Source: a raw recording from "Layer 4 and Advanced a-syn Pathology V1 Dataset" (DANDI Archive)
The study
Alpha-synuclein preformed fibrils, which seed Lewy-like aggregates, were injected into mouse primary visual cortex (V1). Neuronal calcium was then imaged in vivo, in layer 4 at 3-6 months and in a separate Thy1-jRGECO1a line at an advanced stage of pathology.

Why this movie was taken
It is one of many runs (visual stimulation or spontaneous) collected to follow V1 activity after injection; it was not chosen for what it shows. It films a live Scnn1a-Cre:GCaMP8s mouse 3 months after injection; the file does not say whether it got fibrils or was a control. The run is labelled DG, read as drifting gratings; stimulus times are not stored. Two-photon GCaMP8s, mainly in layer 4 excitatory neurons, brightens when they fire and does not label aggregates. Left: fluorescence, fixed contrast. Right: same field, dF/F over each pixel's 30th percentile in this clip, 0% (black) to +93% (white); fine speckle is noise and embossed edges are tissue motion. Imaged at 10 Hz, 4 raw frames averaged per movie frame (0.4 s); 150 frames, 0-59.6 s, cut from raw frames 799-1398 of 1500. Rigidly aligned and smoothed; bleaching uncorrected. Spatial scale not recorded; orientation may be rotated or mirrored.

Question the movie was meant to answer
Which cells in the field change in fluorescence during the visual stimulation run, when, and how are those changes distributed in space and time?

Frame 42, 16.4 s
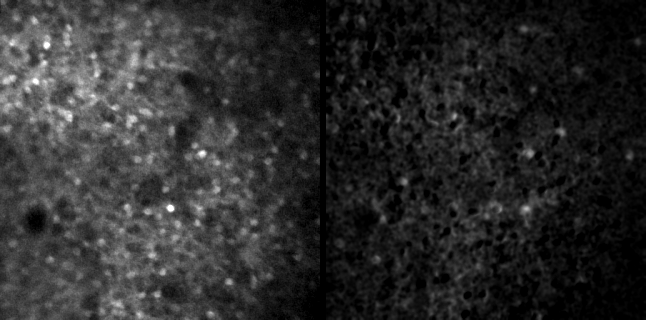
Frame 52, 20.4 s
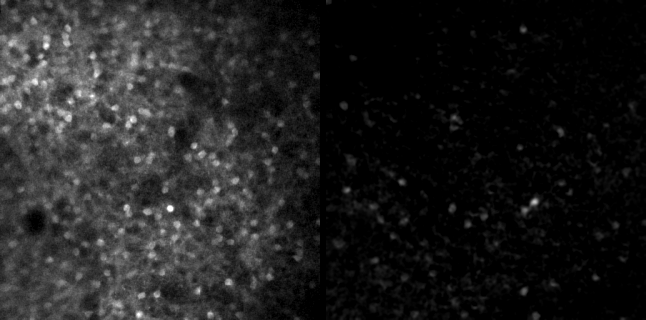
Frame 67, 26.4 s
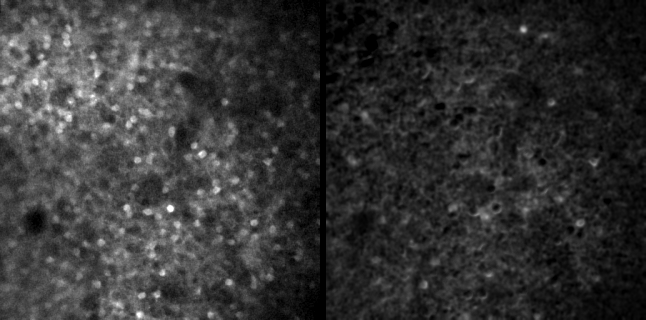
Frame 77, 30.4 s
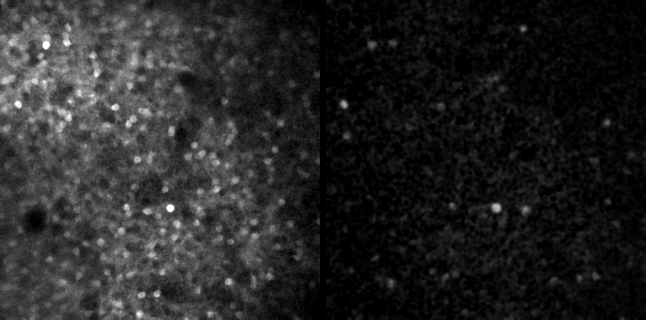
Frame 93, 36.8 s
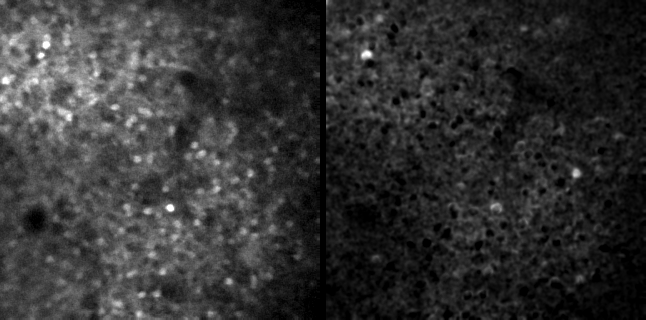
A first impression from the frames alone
A flank neuron is active almost only while the corner group is silent. Seen: on the contact sheets a soma at one fixed place is raised at 16.4, 18.4, 20.4, 23.6-27.2, 30.4-32.0 and 34.0-35.6 s. I cannot find it clearly raised at any sheet time before 16 s or after about 37 s. This window nearly matches the corner's silence. The notes recorded only parts of this (26.4 and 33.6-35.6 s). Inference: the active population may have switched between states, with this cell belonging to the state in which the corner is off. Its dips and rebounds inside the window (near baseline at 32.4 s, peak at 35.2 s) suggest real spiking. The main rival is a small depth offset between the two movements that brought the cell into focus.

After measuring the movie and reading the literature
One neuron's bout, no stable opposition to group
In a mouse visual-cortex movie, one neuron really does stay active for about 25 seconds while a group of cells in the corner falls quiet, but when the group is quiet in a second recording of the same cells the neuron stays dark, so a quiet group is not enough to switch it on.

First, what went against the idea. The claim that this neuron is active when the corner group is silent holds in 56 of 56 quiet frames of this movie but in 2 of 90 quiet frames of a second run of the same field. The reader's proposed opposition is also within chance once one allows that this cell was picked from hundreds: p = 0.17 across 376 non-corner cells. The remaining 900 raw frames, stimulus times, running and a depth reference could not be tested.

The activity itself is real. The soma is not visible until about 15 s, jumps in one 0.4 s frame at 15.6 s, stays raised to 40.4 s and returns to its starting level, with a small event near 48 s. Its mean doubles, 93 to 188, and the rise survives full neuropil subtraction. The bout ends later than the reader thought, and the corner fades gradually rather than switching off.

Could the processing have made it? The panel averages four raw frames, which blurs spikes but cannot create a 25 s rise, and the left panel shows the rise without the baseline division. The excerpt can make it look exclusive: only 600 of 1500 raw frames are seen. A change of focus should move neighbours too; 37 cells within 60 px changed by -6.7% to +7.9% while this cell rose 25%. The patch around it matched its earlier image slightly less well inside the window, so a very local depth change is not wholly excluded.

The cell's silence in the second run is informative: brightness there is matched and the same analysis finds sustained bouts in other cells. That run has no gratings, so an opposition that requires vision remains possible but is supported by one episode.

I first favoured movement as the trigger. The bout begins during the largest tissue displacement and its level follows a movement index (r = 0.55), but 20 of 376 cells follow it more closely, only 1 of 3 movement episodes is a true onset, and 0 of 4 episodes in the spontaneous run bring the cell above threshold. Cause is therefore untested.

The nearest work I opened is PMC11015011, which describes visual cortex cells active and inactivated together. Movement responses of layer 4 cells that depend on visual context (PMC5030095) and changing membership between runs (PMC8376248) are also known. The record reports nothing at this level and no paper was found. Nothing here bears on alpha-synuclein, since this mouse's treatment is unknown. A real, ordinary, single bout.

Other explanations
1. Depth offset. About 8%. Against: no common step, 37 neighbours within ±8%, bright in 22 still frames (mean 182 against 97-100), fast falls such as 283-223-165 in 0.8 s, dark during a larger displacement in the spontaneous run. For: onset falls in a movement, and the patch around the cell matches its pre-window image slightly less well inside the window (0.988-0.989) than after it (0.991-0.993). No z-stack exists here, so a very local depth change is not excluded.

2. Fixed two-state population. About 3%. For: 56/56; other cells share the window. Against: 2/90 in the same field; 18 of 376 non-corner cells at r < -0.5 in the main run and 1 in the spontaneous run.

3. Opposition or movement gating present only during visual stimulation. About 12%. For: fits both runs; neuropil autocorrelation 0.46 at 12 s here, -0.05 in the spontaneous run. Against: one episode; no stimulus times; cell peaks not cleanly 12 s apart.

4. Neuropil leak, bleaching or noise. About 2%. Against: step at coefficient 1, return to baseline, 14 SD size.

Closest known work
Nearest: PMC11015011 (opened at passages): in awake mouse visual cortex, ensemble events pair co-active 'onsemble' with inactivated 'offsemble' cells, and inactivation deepens during running. Same: cells of one field active in opposition. Differs: repeated events over about a second, stimulus-defined; here one 25 s episode. Left as new: nothing established, only a single example of longer duration.

PMC5030095 (opened at passages): layer 2/3 and layer 4 V1 neurons show locomotion responses that depend on darkness or visual stimulation. Same: layer 4, context dependence. Differs: running was measured there.

PMC8376248 (opened at passages): under half of active visual cortex neurons are still active 5 min later. Same: membership changes between runs. Differs: layer 2/3.

PMC8643497 and PMC7318612: not opened beyond the search summary; cortical dysfunction after alpha-synuclein seeding, and z-motion correction.

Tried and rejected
Movement as the main cause: proposed in a first draft, then weakened by an event count (1 true onset in 3 episodes, 0 of 4 above threshold in the spontaneous run), although two of those four gave rises of over 3 SD that stayed below threshold. The detrended index correlates weakly with most cells (median 0.13 and 0.11), so the cell's own 0.31 and 0.19 are partly a shared motion or neuropil effect. Depth offset: checks. Neuropil: a check. Stimulus locking: hint in neuropil only. Positive control for the silent run: the same analysis finds 39 sustained bouts there, one corner cell going from 255 to 730, with local brightness matched (255 and 265). Tests that could not be run: the remaining 900 raw frames of this run, stimulus times, running, pupil, a z-stack.

